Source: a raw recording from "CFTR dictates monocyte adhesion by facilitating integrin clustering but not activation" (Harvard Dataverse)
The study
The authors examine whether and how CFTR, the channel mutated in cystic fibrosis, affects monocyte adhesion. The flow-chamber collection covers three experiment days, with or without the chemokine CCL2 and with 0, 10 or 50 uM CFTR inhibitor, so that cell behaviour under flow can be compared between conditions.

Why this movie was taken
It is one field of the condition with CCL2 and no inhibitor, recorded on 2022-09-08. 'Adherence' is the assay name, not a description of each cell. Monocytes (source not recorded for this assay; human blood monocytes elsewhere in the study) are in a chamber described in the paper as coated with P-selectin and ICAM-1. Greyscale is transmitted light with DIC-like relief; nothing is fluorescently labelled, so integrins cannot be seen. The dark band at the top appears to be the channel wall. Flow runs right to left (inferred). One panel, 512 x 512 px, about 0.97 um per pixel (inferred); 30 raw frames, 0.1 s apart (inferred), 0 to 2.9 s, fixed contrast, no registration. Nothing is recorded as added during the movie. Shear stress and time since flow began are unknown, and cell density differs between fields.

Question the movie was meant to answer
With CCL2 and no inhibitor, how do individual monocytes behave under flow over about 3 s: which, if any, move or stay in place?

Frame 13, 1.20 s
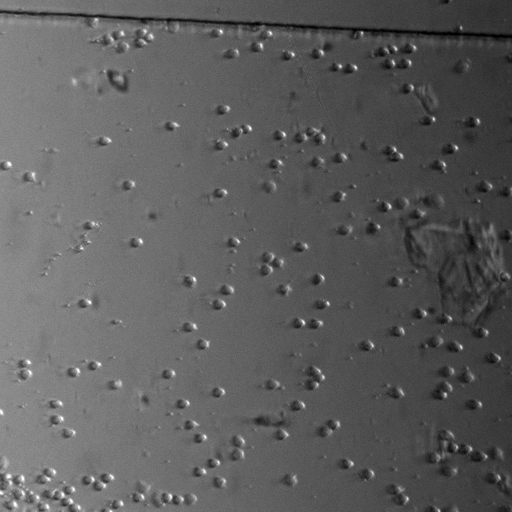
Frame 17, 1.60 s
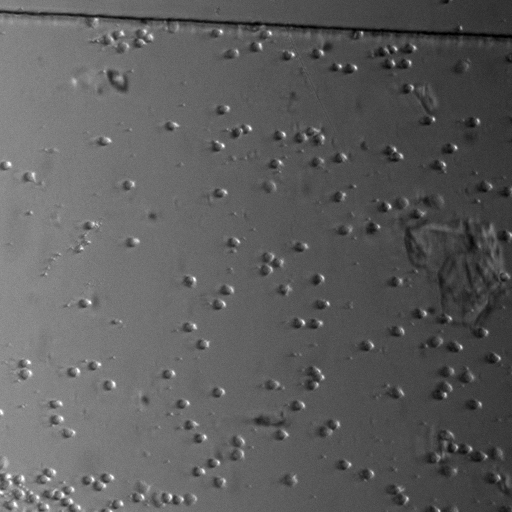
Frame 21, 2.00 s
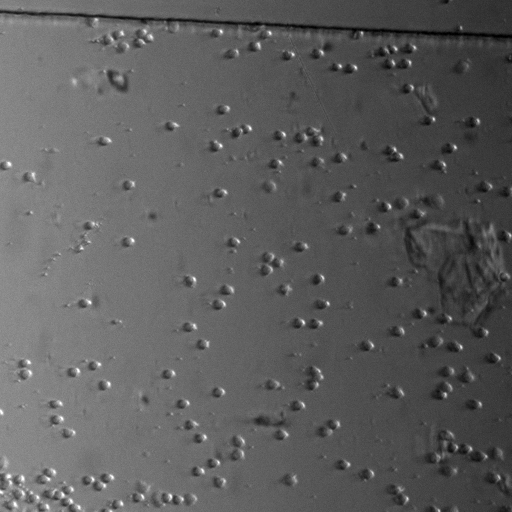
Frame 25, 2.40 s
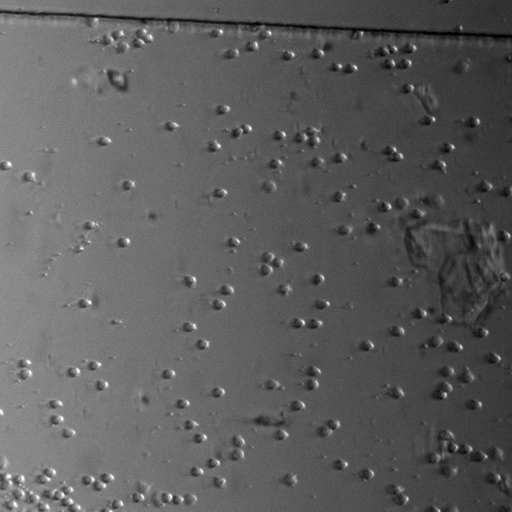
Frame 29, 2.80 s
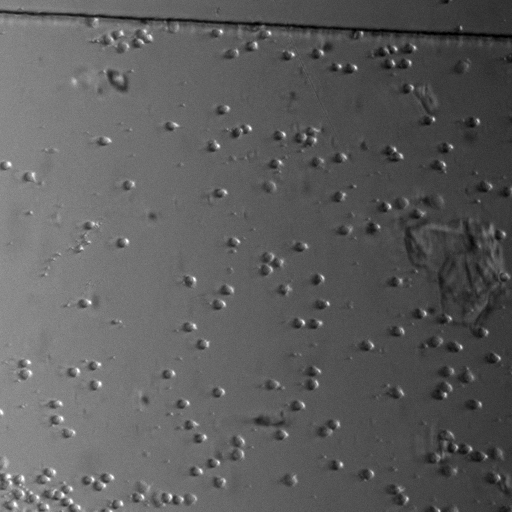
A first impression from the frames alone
Two slow rollers each make two abrupt steps of similar size, about 4-5 µm, with brakes between. The first cell moves about 5 µm between 1.1 and 1.3 s and about 4 µm between 2.6 and 2.7 s. The second moves roughly 4-5 µm from 1.5 to 1.7 s and about 4 µm from 2.0 to 2.2 s. The fixed particles and neighbours stay still. A recurring step size below one cell diameter suggests a characteristic length, such as the distance over which a replacement tether pulls taut or the spacing between clusters of bonds. In neutrophils, tether breakage on P-selectin gives microjumps (PMC4928115). A common length in CCL2-treated monocytes is my inference from only four steps.

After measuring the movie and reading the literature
Rolling monocytes lurch; no common step length found
Two slowly rolling monocytes do lurch forward by about 3–5 µm between creeping phases, but across six movies the 21 lurches of at least 2 µm, made by 15 of 100 tracked cells, ranged from 2.2 to 9.9 µm with no common length outside the first field, as in ordinary jerky rolling.

Monocytes rolling on P-selectin are held by short-lived attachments, so uneven progress is expected. The question is whether two cells reveal a repeated step length.

The lurches are real. One cell advances 5.3 µm over frames 12-14 and 5.1 µm over frames 26-28; the other 4.7 µm over frames 16-18 and 3.1 to 4.0 µm over frames 21-24. Static neighbours hold within about 0.1 pixel, the field does not drift and no frames repeat. A centroid measure agrees, and crops show isolated cells passing fixed neighbours. But the first cell makes a third run between its two, the pauses are mostly creep, and sizes depend on where a step is said to start: at 1.5 µm per frame the four become 5.3, 3.7, 4.7 and 1.8 µm.

Some evidence favours a common length. At one threshold, 4 of 5 lurches in this field fall between 4 and 5.5 µm, against 2 of 16 in the other five movies (p 0.011). This was tested after the pattern was seen, rests on two cells and vanishes at other thresholds. Lurches within a cell are weakly alike (p 0.076), but not outside this field (p 0.28). Overall spread alone cannot separate narrow steps from a broad distribution at this sample size.

The balance is against it. Of 100 tracked cells, 15 made lurches of at least 2 µm, 21 in all, from 2.2 to 9.9 µm. Outside this field 2 of 16 lie in the band, against 3.2 expected from an exponential tail; simulated 4.5 µm steps would put 55% there with 15% spread and 38% with 30%, but only 24% with 50%. Median run length falls from 4.05 to 1.79 µm as sampling goes from 0.3 to 0.1 s, which simulated fixed steps do not do. Looser quality control gives 4 of 23. Thus a fairly narrow common length is disfavoured, while a loose or private one is untested. Sampling at 10 frames per second, one to three frames per lurch, could itself make sizes look equal.

The cause is inferred: loss of a load-bearing bond or tether, then recapture. None is visible. Flow pulses are unlikely, as cells do not detectably lurch together. Microjumps after tether breakage are known in neutrophils on P-selectin, with tethers of 1.2 to 30 µm and jumps of about 2 µm. Monocytic cells pulled from VCAM-1 form tethers averaging 4.5 µm, but 10.6 µm with CCL2.

The source paper could not be opened; its record mentions no step lengths. The observation is ordinary, and its proposed meaning is not supported.

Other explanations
1. A common narrow step length (tether or bond-cluster spacing). For: 4 of 5 discovery-field lurches in 4-5.5 µm at one threshold. Against: 2 of 16 elsewhere, threshold dependence, frame-rate dependence. About 4%.

2. A length private to each cell, or a loosely preferred length. For: weak within-cell similarity, p 0.076. Against: p 0.28 without the discovery field. Not excluded; about 6%.

3. Flow pulsation. Against: A and B lurch at different times and mean pairwise correlation lies inside the time-shift null in all six movies, though close to its upper limit in one (NA field 4: 0.020 against 0.022). About 2%.

4. Tracking artefact, drift or repeated frames producing the lurches. Against: static cells hold, no repeats, two measures agree. About 1%. The sampling itself, however, can produce the apparent equality of sizes: at 10 frames/s a lurch spans 1-3 frames and its measured size depends on threshold.

5. Uneven stickiness around the cell, as in HL-60. Its period is the circumference, about 35 µm for an assumed 11 µm cell, more than the travel here. Could contribute; predicts no 4-5 µm length.

6. Contact with another cell or debris. Both cells look isolated during the steps viewed.

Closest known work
Nearest: PMC4928115 (opened). Mouse neutrophils on P-selectin at 6-10 dyn/cm²: breaking a tether gives a microjump (1.7 times the next frame's displacement); tethers 1.2-30 µm. Same: abrupt lurches in slow rolling on P-selectin. Differs: cell type, visible tethers, known shear. What is left as new: only that similar lurches are counted in monocytes in this chamber; no new length or mechanism.

PMC8230032 (opened): review of neutrophil tethers; tether loss gives a sudden jump of about 2 µm and 'jerky' motion.

PMC3656870 (opened): THP-1 cells pulled from VCAM-1 by AFM; mean tether length 4.5 µm untreated, 10.6 µm with MCP-1 (CCL2). The untreated figure resembles 4-5 µm, but ligand and method differ and the CCL2 figure does not match.

PMC5349612 (opened): rolling HL-60 on P-selectin; adhesion pattern repeats once per circumference, a far longer length.

PMC13685610 (opened): follow-up on actin and integrin clustering; no step-length analysis in the passages read.

PMC4474963 (abstract only): simulated neutrophil tethering and rolling.

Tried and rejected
Tried and found nothing: an excess at 4-5.5 µm outside the discovery field, synchrony between cells, drift, repeated frames.

My first version said a synthetic 4.5 µm quantal population would have been recognised. Repeated simulation at n=21 shows that this was too strong: CV cannot separate the models, and the band fraction excludes only a fairly narrow length.

Tightness: four random runs of at least 3 µm from other fields are as tight as a reference set of discovery-field runs (5.3, 5.1, 4.7, 3.1 µm; CV 0.19) in 18.5% of draws, before allowing for choosing the cells.

The exponential KS test (p 0.58) used a fitted mean and is lenient.

A condition effect is not claimed: cells with a lurch of at least 2 µm are 6 of 27 (CCL2, no inhibitor), 6 of 60 (no CCL2, 0 and 50 µM pooled), 3 of 13 (CCL2 + 50 µM); Fisher p 0.18 for the first two. Post hoc, one to three fields each, differing densities.

Could not be run: faster imaging, tether dye, PSGL-1 or integrin blockade, longer tracks.

